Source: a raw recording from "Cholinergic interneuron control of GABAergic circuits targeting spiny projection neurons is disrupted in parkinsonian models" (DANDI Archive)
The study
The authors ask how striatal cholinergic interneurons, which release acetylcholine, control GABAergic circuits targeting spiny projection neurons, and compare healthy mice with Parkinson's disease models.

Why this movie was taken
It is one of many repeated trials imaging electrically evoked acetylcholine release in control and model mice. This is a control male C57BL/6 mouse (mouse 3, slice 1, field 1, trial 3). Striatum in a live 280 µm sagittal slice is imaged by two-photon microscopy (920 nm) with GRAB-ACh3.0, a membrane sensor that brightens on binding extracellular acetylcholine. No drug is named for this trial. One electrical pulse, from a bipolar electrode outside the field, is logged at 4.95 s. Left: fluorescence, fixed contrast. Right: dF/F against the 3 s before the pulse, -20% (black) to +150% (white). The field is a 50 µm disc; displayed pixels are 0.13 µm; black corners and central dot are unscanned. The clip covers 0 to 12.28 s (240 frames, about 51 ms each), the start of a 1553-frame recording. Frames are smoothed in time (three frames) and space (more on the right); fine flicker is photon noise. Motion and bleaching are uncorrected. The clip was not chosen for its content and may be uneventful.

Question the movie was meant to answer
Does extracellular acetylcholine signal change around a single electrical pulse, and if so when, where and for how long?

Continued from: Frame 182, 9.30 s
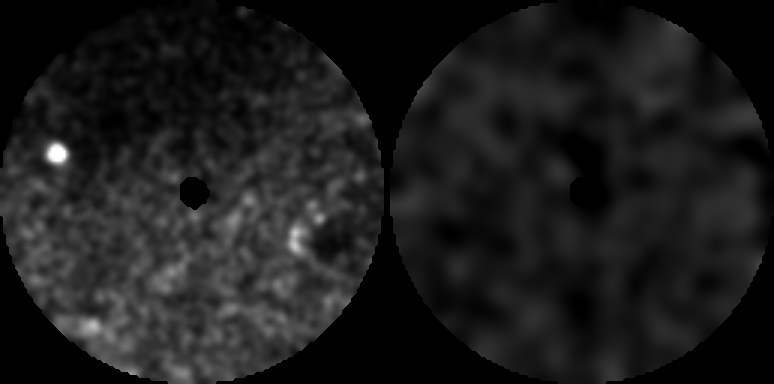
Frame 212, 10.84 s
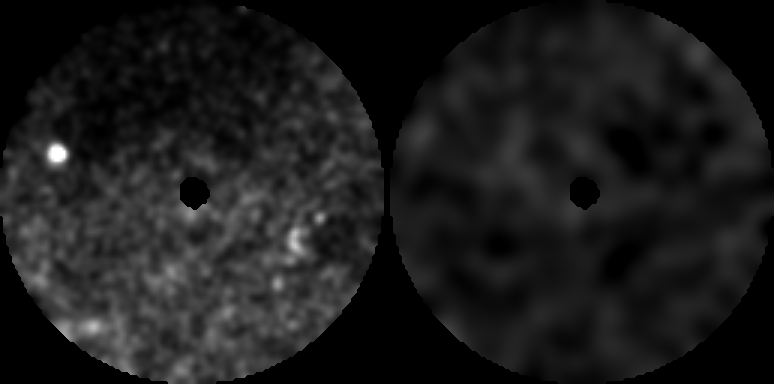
The striatal neuropil shows no late cholinergic volley or spontaneous field-wide release from about 4.3 to 5.9 s after the pulse. Its mean dF/F is now about 4 to 5% below the reference. Small raised and dark dF/F patches, including those around the sensor-poor zone's border, change place or shape between sampled moments, so they are most likely noise.

The sensor-rich neuropil looks slightly darker in dF/F than the sensor-poor zone, but dF/F damps dim tissue; the fluorescence itself has fallen by a similar few percent in both. A fall in tonic acetylcholine should instead show best where working GRAB-ACh3.0 is dense. The decline also began seconds before the pulse, has slowed smoothly and has no clear onset or rebound. Slow bleaching is therefore the likeliest cause, and it is weak evidence for a pause in cholinergic firing.

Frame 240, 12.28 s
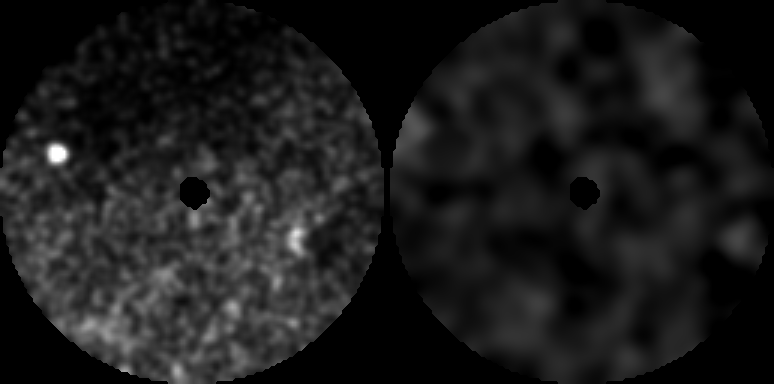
The striatal neuropil remains close to its resting acetylcholine level from about 5.9 to 7.3 s after the pulse, with no late cholinergic volley or spontaneous field-wide release. Most raised and dark dF/F patches, including those beside the unscanned centre, shift or change shape between sampled moments. The raised patch over the round void and the streak near the sensor-poor zone are weak at 12.28 s and within the range of earlier flicker, so neither is evidence of local release.

The slight darkening of the sensor-rich neuropil, about 4%, has neither deepened nor rebounded, as expected from bleaching that has slowed; a pause in cholinergic firing remains unproven. In this trial, one pulse probably drove one brief, nearly synchronous release across the sensor-rich neuropil. The signal peaked within about 100 ms at a mean near 65%, halved over the next 150 ms or so and was essentially gone by 600 ms, as hydrolysis and sensor unbinding would predict.

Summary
Striatal cholinergic interneurons spread dense axons through the neuropil, and acetylcholinesterase rapidly removes what they release. From 0 to about 4.8 s, GRAB-ACh3.0 reported no release event: any spontaneous release was too small or too unsynchronised to resolve. Its signal sank slowly from about 6% above to 2% below the reference, most simply by bleaching. Around the pulse logged at 4.95 s, acetylcholine rose almost together across the sensor-rich neuropil, probably because the pulse fired many cholinergic axons at once. Mean dF/F peaked near 62 to 66% at 4.98 to 5.04 s (most tissue 45 to 85%), then fell across the field to about 41% by 5.14 s and 18% by 5.29 s. It was within about 10% of baseline by 5.55 s. The decline fits a single exponential of about 0.2 s, as expected for one brief release followed by hydrolysis and sensor unbinding, which this trace cannot separate. The round void and sensor-poor zone responded weakly. From about 5.6 to 12.28 s the neuropil showed no second release and no convincing dip.

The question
Yes. Extracellular acetylcholine signal rises after a single pulse, and this trial answers the question clearly for the main response. The baseline holds no transient, only slow drift. The rise is clear at 4.93 and 4.98 s, and the peak comes within about 100 ms of the pulse. The signal halves about 150 ms after the peak (5.19 s) and is essentially gone by 600 ms (5.55 s). It covers nearly all sensor-rich neuropil without a visible source; the centre leads the rim by about a frame, as an inward scan would produce and as three other control recordings also show. The hint at 4.88 s is probably smoothing spillover. Exact onset, release sites, absolute concentration and a small pause remain unresolved, and one control trial cannot address the disease comparison.

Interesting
1. The neuropil rose and fell together, right up to the round void. Modelling puts cholinergic release sites only a micrometre or two apart and suggests short-range spread (PMC8878708), so a shared signal may come from many nearby sites firing at once. The unresponsive profile is about 11 µm across and includes a bright clump that did not respond, perhaps one cell body with autofluorescent lysosomes. The bright patch near the rim did respond, so it carries working sensor. I am confident of the broad response, less so of the cell. A cell fill, emission spectra and weaker pulses would help.

2. No clear pause followed the release. The slow late darkening began before the pulse and was similar in sensor-rich and sensor-poor tissue, so bleaching is the likeliest cause. In other slices a pause after one driven spike lasts about 0.6 s (PMC12187130) and would lie mostly under this decay. My confidence is moderate on bleaching, low on whether cells paused. Averaged trials with cell-attached recordings, plus a muscarinic antagonist to find the sensor's floor, would help.

3. One small spot at the edge of the sensor-poor zone stayed near 70% until 5.24 s, when its surroundings had fallen to about 23%, then faded over the next 300 ms. It outlasted the smoothing and exceeded baseline noise, so clearance or unbinding may be slower there. My confidence is low, because the site is dim and this is one trial; repeated trials at this field would test it.

